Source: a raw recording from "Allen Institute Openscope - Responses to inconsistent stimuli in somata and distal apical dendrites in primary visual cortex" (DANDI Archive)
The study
Mice were habituated to repeating, consistent visual sequences. Inconsistent events were then introduced over sessions of two-photon calcium imaging of cell bodies or distal apical dendrites of layer 2/3 or layer 5 pyramidal neurons in primary visual cortex.

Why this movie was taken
It is one excerpt of 50 sessions in 13 mice, collected to compare responses across compartments and with experience; it was not chosen for its content. Awake head-fixed male mouse 433451 (Rbp4-Cre_KL100;Camk2a-tTA;Ai93, 105 days), third of three deposited sessions. Distal apical dendrites of layer 5 neurons, 20 µm deep, single plane; GCaMP6f brightens when calcium rises. Left: fluorescence, fixed contrast. Right: dF/F against each pixel's median in this clip, 0% black to +150% white, dim pixels damped. 160 frames, 0 to 47.58 s, about 0.3 s each (9 raw frames averaged, so about one image per frame); 1.04 µm pixels, smoothed, motion-corrected by the authors, no bleaching correction. Throughout, Gabor images A, B, C, D then grey, 0.3 s each, repeat every 1.5 s (first A at 0.1 s); mean orientation varies between repeats. An inconsistent image replaces D at 17.5 and 19.0 s. The mouse is almost still; pupil diameter ranges from about 0.31 to 0.53 mm, largest around 10 to 16 s.

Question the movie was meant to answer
Does dendritic calcium change during the sequences and at the inconsistent images, and if so where and when?

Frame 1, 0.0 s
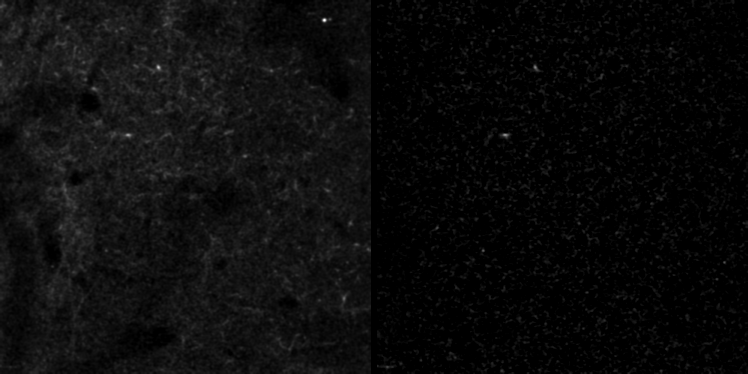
Layer 5 pyramidal neurons of primary visual cortex send their apical tufts up into layer 1, and this plane, 20 µm deep, cuts through those thin branches far from their cell bodies. The fine threads and dots are GCaMP6f-filled dendrite segments from many intermingled neurons; the dark gaps and bands are probably vessels and unlabelled cells. In other work, tufts receive feedback from higher areas and thalamus alongside local input. Their calcium rises through NMDA receptors and voltage-gated channels during local spikes, or when somatic spikes propagate back up the trunk. The experiment asks whether tuft calcium follows the repeating A-B-C-D-grey sequence, and whether it changes when an unexpected image replaces D, as it might if feedback carries predictions.

At the start the tufts are mostly quiet. Only two short segments stand clearly above their clip median in dF/F, and their small size fits local dendritic activity, although one plane could hide the rest of an active branch. The brightest spot in the fluorescence has no clear dF/F counterpart, so it is near its usual level rather than newly active. The scattered faint flecks are mostly noise. Because the first A begins only at 0.1 s, too late for visual input to have raised tuft calcium here, these two signals are probably spontaneous or left over from earlier images.

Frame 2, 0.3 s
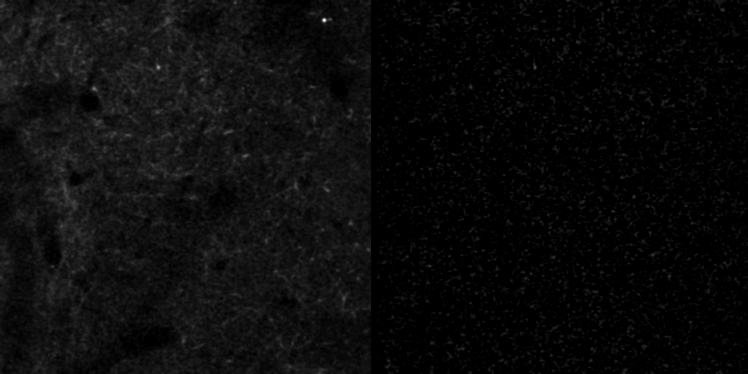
The two active tuft segments are returning to rest, and no other branch has taken over. The segment that was brightest in dF/F has dropped to the level of its surroundings, while the upper one keeps only a faint remnant. A fall within about 0.3 s fits a brief calcium transient: entry stops, then buffers, pumps and exchangers probably clear calcium from these thin, low-volume branches, and GCaMP6f releases its calcium quickly enough to follow. A small shift in depth could also hide a thin branch, but neighbouring dendrites and the dark gaps look unchanged, which makes that less likely.

Image A has now been on long enough for visual input to reach cortex, yet the tufts show no shared rise above the noise. The two early signals faded while A was being shown, so A did not sustain them. One presentation cannot rule out weak or sparse responses, especially when each segment is so small.

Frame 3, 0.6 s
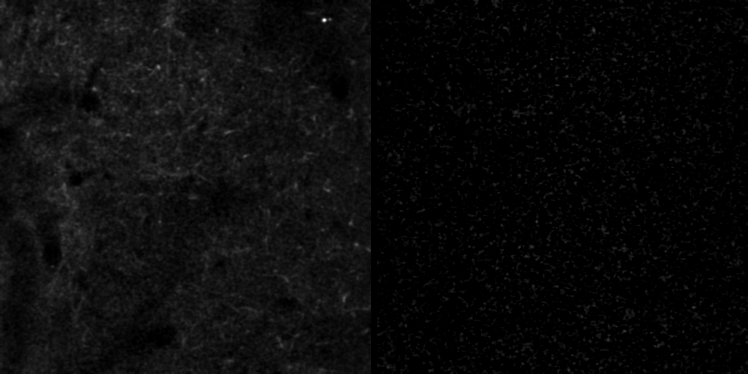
The tufts stay quiet as the sequence moves from A into B, which came on at 0.4 s and gives way to C at 0.7 s. The faint remnant in the upper segment has now sunk into the surrounding flicker, completing the return to rest. No other segment rises clearly above its clip median: the specks in dF/F are about as faint as before and fall in different places, as noise would, without tracing a branch.

The average fluorescence of the tissue is also unchanged from 0.3 s, so neither A nor the arrival of B has produced even a weak shared calcium rise visible here. Synaptic input may still be reaching these branches, because small depolarizations that do not open enough NMDA receptors or voltage-gated channels would probably leave GCaMP6f near baseline. The dark gaps and neighbouring fibres hold their pattern, so a shift in depth is not needed to explain the quiet.

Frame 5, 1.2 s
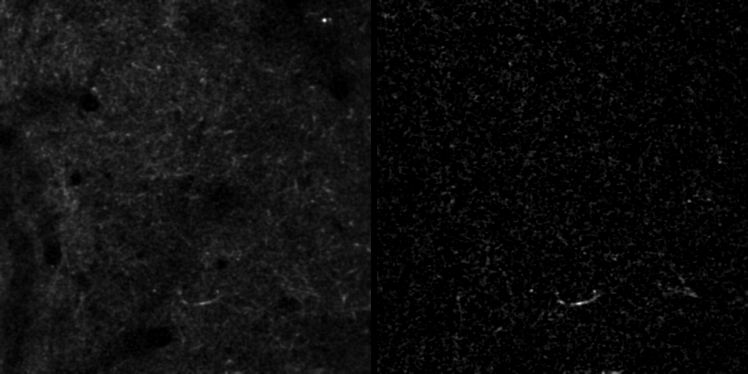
One layer 5 tuft branch has fired a strong calcium transient while a weaker calcium rise spreads through the whole field. A curved segment roughly 50 µm long, indistinguishable from its surroundings at 0.9 s, now stands out in both fluorescence and dF/F. It lit along its length within one frame, too fast here to show where calcium entry began. Such an extended rise suggests regenerative entry, either a local NMDA or calcium spike or a backpropagating spike; a single plane cannot separate these. Small bright spots beside the curve may be spines, parts of the same branch crossing the plane, or unrelated processes. A fainter, branching patch and a spot at the lower edge of the field are also active; whether they share a neuron is unknown.

Between the bright branches, tissue fluorescence had already risen about 8% at 0.9 s, during C, and is now about 11% above its level during A and B. Because the pattern of fibres and dark gaps holds still, movement is an unlikely cause, and many weakly active thin processes, in and just out of focus, probably contribute. D began at 1.0 s, so the curved branch could be answering D or, with a delay, C, or firing spontaneously, while the field-wide rise began before D.

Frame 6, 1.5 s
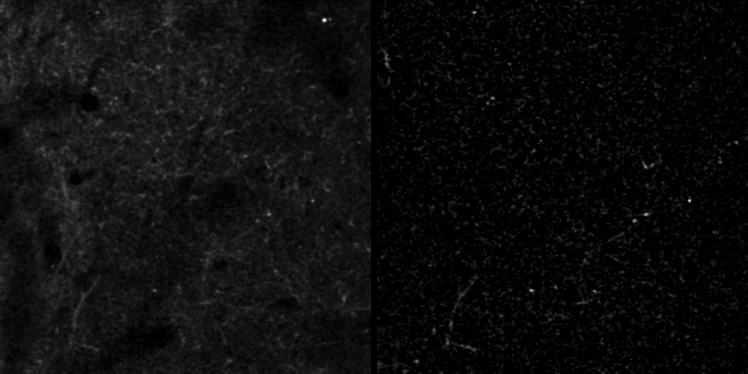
Tuft activity has moved to different branches: the curved segment has fallen to a faint central remnant within one frame, while a longer branch has switched on near the opposite lower corner. This branch, roughly 100 µm long with a sharp bend, is visible in both fluorescence and dF/F. Its extended rise again suggests regenerative entry or a backpropagating spike. A beaded, oblique segment and a few short pieces elsewhere also rose, probably parts of different tufts cutting through the plane.

The patch and lower-edge spot active at 1.2 s are gone. Of the small spots flanking the curve, one stayed bright and another brightened as the shaft fell, so they probably belong to spines or to unrelated processes rather than to the same shaft.

Grey replaced D at 1.3 s, so these rises could be delayed D responses, responses to its offset, or spontaneous. The bright branches remain sparse and scattered. The weak field-wide calcium rise is only just past its peak, with tissue fluorescence still about 9% above its level during A and B, so many processes outside the bright branches are probably still weakly active.

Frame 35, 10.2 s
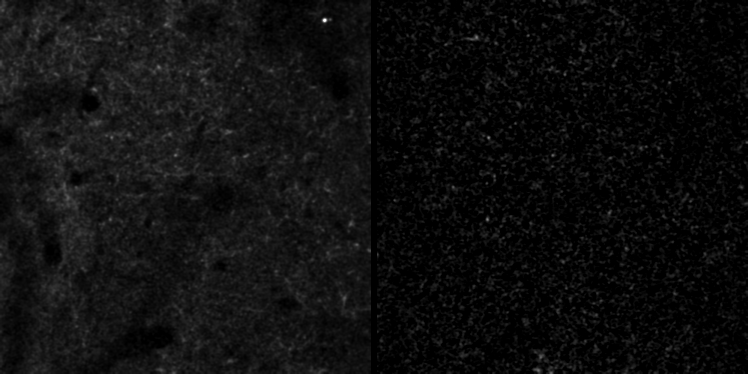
By 10.2 s few layer 5 tuft branches are strongly active, yet the weak field-wide calcium rise is back as D is shown. Only a faint thin streak near one edge and a small patch at the opposite edge stand out, but the tissue between them is about 9% brighter than during this cycle's A and B. That shared rise has accompanied D and early grey in five of the seven cycles so far and was absent in the cycles beginning at 1.6 and 4.6 s. Its dependence on repeats fits input that varies with orientation or cortical state better than screen light, which should return every time.

Bright branches have fired in brief bursts. At 2.7 s five short pieces near the upper edge lit together, intensely, and were nearly gone by 3.3 s; several more on one side fired at 3.9 to 4.5 s. At 9.0 s, late in grey, a bent segment, two intense spots and a scattered set of small beads lit together, and little remained by 9.3 s. A weaker group followed at 9.6 s.

The curved branch that fired at 1.2 s is silent now and was silent during D at 8.7 s, which weakens the idea that it responds reliably to D, although mean orientation varies between repeats.

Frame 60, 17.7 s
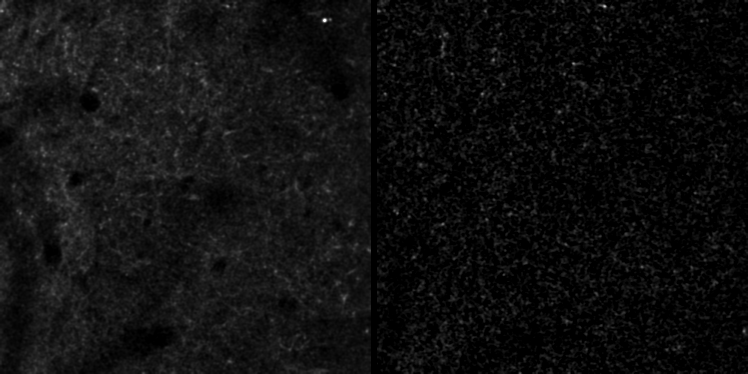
The layer 5 tufts are quiet again after the strongest activity so far, and 0.2 s after the first inconsistent image replaced D they show only the kind of field-wide rise that ordinary Ds bring. One short segment at the edge has newly lit. This is still early, since feedback and GCaMP6f's rise could delay a response.

The large burst ran from about 10.5 to 14.7 s. A few branches lit first; then, as D gave way to grey at 12.0 s, about 34 separate segments were active at once, including a smooth branch more than 100 µm long that stayed bright for about 1.2 s. A second wave at 13.2 to 13.8 s recruited mostly other branches and a row of small beads. Tissue between the bright branches also rose, and its peaks again fell around D and early grey. Pupil diameter was near its largest, so arousal probably made tufts easier to recruit; in other work noradrenergic and cholinergic axons in layer 1 track pupil size (PMC5105162).

A smaller event peaked at 16.2 s, during a consistent D: a branched cluster, a beaded thread and an oblique lower branch. The oblique branch had begun rising at 15.6 s, during B, and declined slowly until 17.4 s, probably through repeated firing. Strong activity across many branches evidently does not require a violated expectation.

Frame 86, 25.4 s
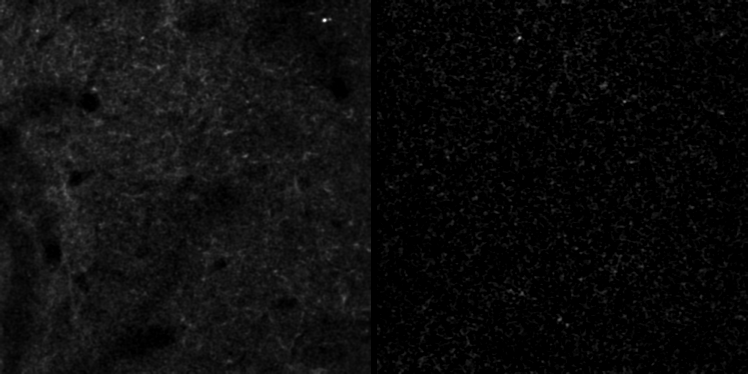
By 25.4 s the layer 5 tufts are nearly silent, after a strong burst that followed the first inconsistent image. At 18.0 s, about 0.45 s after that image began, 14 or so segments lit together along a branching path with several intense spots. At 18.3 s the long smooth branch active at 12.0 s joined faintly, and by 18.9 s most had faded. After the second inconsistent image fewer fired, about ten segments at 19.5 s. Two spots about 60 µm apart were bright after both images, but one was already rising at 18.9 s, about when the second image appeared. The weak field-wide rise was about 11% in the first of these cycles and 5% in the second, against 9 to 11% in the ordinary cycles that followed. The first image may thus have recruited tufts, but the second did not repeat it, and the pupil was still dilated.

The bent branch from 1.5 s fired again at 18.9 s, during C. A four-piece cluster lit at 19.5 s and again at 21.5 s, an ordinary cycle, so it is not selective for surprise. At 23.6 to 24.2 s a beaded thread more than 200 µm long was active from D into the next A. It could be one dendrite weaving through the plane or an axon with boutons, since layer 1 label in Rbp4 mice may be dendritic or axonal (PMC11469677).

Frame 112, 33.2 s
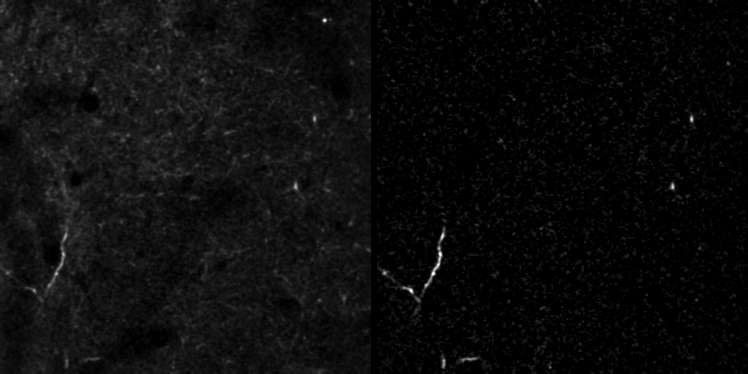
A layer 5 tuft has just become active at one side of the field, while an earlier, more intense calcium event winds down. Two arms, roughly 130 µm in total, lit together during grey at 32.9 s and are brighter now, about 0.1 s into A, so this A did not start the event. Their meeting point is probably a branch fork invaded by a regenerative or backpropagating spike. Two short pieces at the lower edge rose alongside and may belong to the same neuron.

The fading event is in a compact spot and a three-pronged process. Both lit between B and C, stayed intense through D into grey, and dropped together, which suggests branches of one neuron with prolonged or repeated firing.

Some branches now show a repeated timing. Two short segments about 70 µm apart lit together with D at 31.1 and 32.6 s, as they had at 11.7, 13.2 and 20.6 s, and faded within about a frame each time. They skipped many other Ds, so D or C may drive them only at some orientations or states. A set of small beads spread over more than 300 µm, active at 9.0, 12.0 and 13.5 s, returned at 31.4 s in early grey, as one axon or tuft would. The bent branch of 1.5 s, by contrast, fired at 29.6 s during D. The weak field-wide rise accompanied each D, usually 5 to 9% above A and B.

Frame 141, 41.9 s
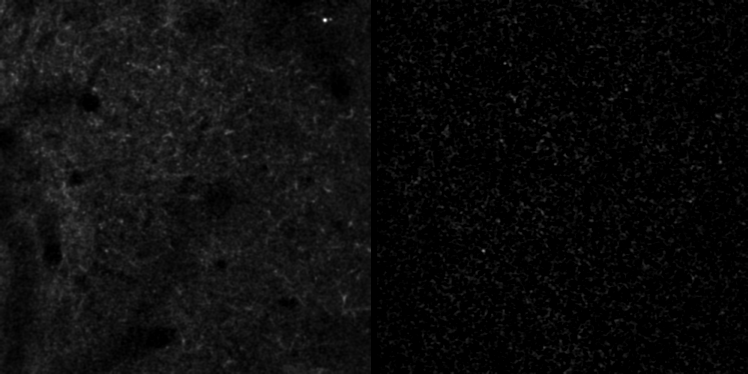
The layer 5 tufts have returned to near silence just after D gave way to grey, following several strong events. At 34.4 s, in grey, about 20 segments lit together, including the widely spread beads last active at 31.4 s; the beads lit again at 38.9 s. At 35.3 s, during C, a smooth branch about 240 µm long fired with other segments and had faded by 35.9 s. It is the branch that stayed bright for about 1.2 s in the burst at 12.0 s, so the same dendrite fires for different durations. From 37.1 to 38.0 s a short process near the lower edge stayed intensely bright through D, grey, A and B, probably by repeated firing. At 40.1 to 40.4 s an intense spot and several short pieces lit, and the spot outlasted them into A.

The paired segments lit with D at 34.1, 37.1, 38.6 and 40.1 s but were silent at 35.6 and 41.6 s. Across the clip so far they have been clearly active only from D into grey or the next A, which makes a sequence-linked response likely, though D itself and a delayed effect of C cannot be separated.

The weak field-wide rise reached 6 to 12% around each D and early grey and is now fading. It is larger where baseline fluorescence is higher, as calcium in labelled processes would be; added screen light should lift dim and bright tissue alike.

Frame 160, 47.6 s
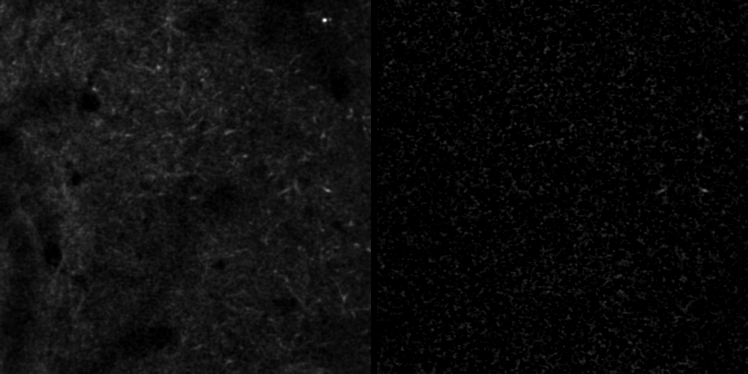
The layer 5 tufts end the clip quietly, with two short oblique pieces and spots near one edge just brightening as D comes on. Their shared onset would fit one tuft crossing the plane twice, but that is a guess, and input during C or spontaneous firing is at least as likely a cause as D, which has only just appeared.

The main event since 41.9 s came at 44.9 s, as an ordinary D gave way to grey. About 24 segments were active together, among them the bent branch that had fired at 1.5, 18.9 and 29.6 s, several short thick pieces, and the widely spread beads, which stayed visible until about 45.8 s. The beads had also lit at 43.4 s, one cycle earlier in the same phase. In the cycle of the burst the tissue between bright branches rose about 16% above its level during A and B, the largest such rise in the clip, and it did so with no violated expectation and a pupil that had narrowed again.

In the next cycle the field-wide rise was barely 1%, although a few beads near one edge and an adjacent streak lit around D and grey. The same sequence thus drives the tufts strongly, weakly or hardly at all from repeat to repeat, which fits dependence on orientation or on recent activity and state. Nothing here singles out the inconsistent images.

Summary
Layer 5 apical tufts in layer 1 receive local and feedback input. Calcium enters their thin branches during local dendritic spikes or backpropagating somatic spikes, and GCaMP6f reports it. Here two signals ran together. Bright branches fired sparsely, in bursts: short pieces at 2.7 s, the largest burst from 10.5 to 14.7 s with about 34 segments at 12.0 s, then others at 18.0, 34.4, 35.3 and 44.9 s, with near silence between. A weaker calcium rise covered the whole field in most sequence cycles.

Many transients ended within one or two frames, but some lasted about 1.2 s, probably through repeated firing. The same branches returned: a bent one at 1.5, 18.9, 29.6 and 44.9 s, and a smooth one about 240 µm long at 12.0 and 35.3 s. Extended rises fit regenerative or backpropagating spikes, which this plane cannot separate; in other work most V1 layer 5 tuft transients are tuft-wide and coupled to the soma (PMC6974354).

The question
Dendritic calcium does change during the sequences. Between bright branches, fluorescence was lowest in A and B, rose from C, and peaked in D and early grey, typically about 9% higher, in 28 of 32 cycles. Lateral drift was negligible, and the rise scaled with local fluorescence. A flowing-squares session in this mouse lacked the rhythm, and other Gabor sessions had weaker rhythms with different phases. Calcium is therefore more likely than screen light or movement, though a small optical contribution is not excluded. Two paired segments also fired with D in about ten cycles, and a set of beads fired from early grey in about nine, but neither did so in every cycle.

For the inconsistent images the answer is open. A burst of about 14 segments came at 18.0 s, about 0.45 s after the first, but activity after the second was weaker, and the field-wide rise was 11% and then 5%. Comparable bursts, and the largest field-wide rise (16%, 44.9 s), came with ordinary Ds. Two spots were bright after both images, yet one began rising about when the second appeared, and both also lit at 28.1 s. Two presentations cannot establish or exclude a response.

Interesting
First, the paired segments, about 70 µm apart, were almost never clearly active outside D and the frames just after it, and they came in runs of cycles. One tuft may answer D, or C with a delay, only at certain orientations or states. Confidence is moderate; aligning many repeats to each cycle's orientation, and omitting D, would test it.

Second, the largest burst came when the pupil was widest, and slow tissue fluorescence followed pupil diameter (correlation about 0.9). Arousal-related noradrenaline or acetylcholine, which track the pupil in layer 1 (PMC5105162), could make tufts more excitable. Confidence is moderate for the association and low for the cause: an earlier session of this mouse lacked the slow correlation. Manipulating either input would test it.

Third, the beads spread over more than 300 µm that lit together from early grey, and the beaded thread at 23.9 s, might be layer 5 axons with boutons, since layer 1 label in Rbp4 mice may be axonal or dendritic (PMC11469677). Some "tuft" signals could then be output rather than input. Confidence is low; volumetric reconstruction, or soma- or dendrite-restricted GCaMP, would tell.

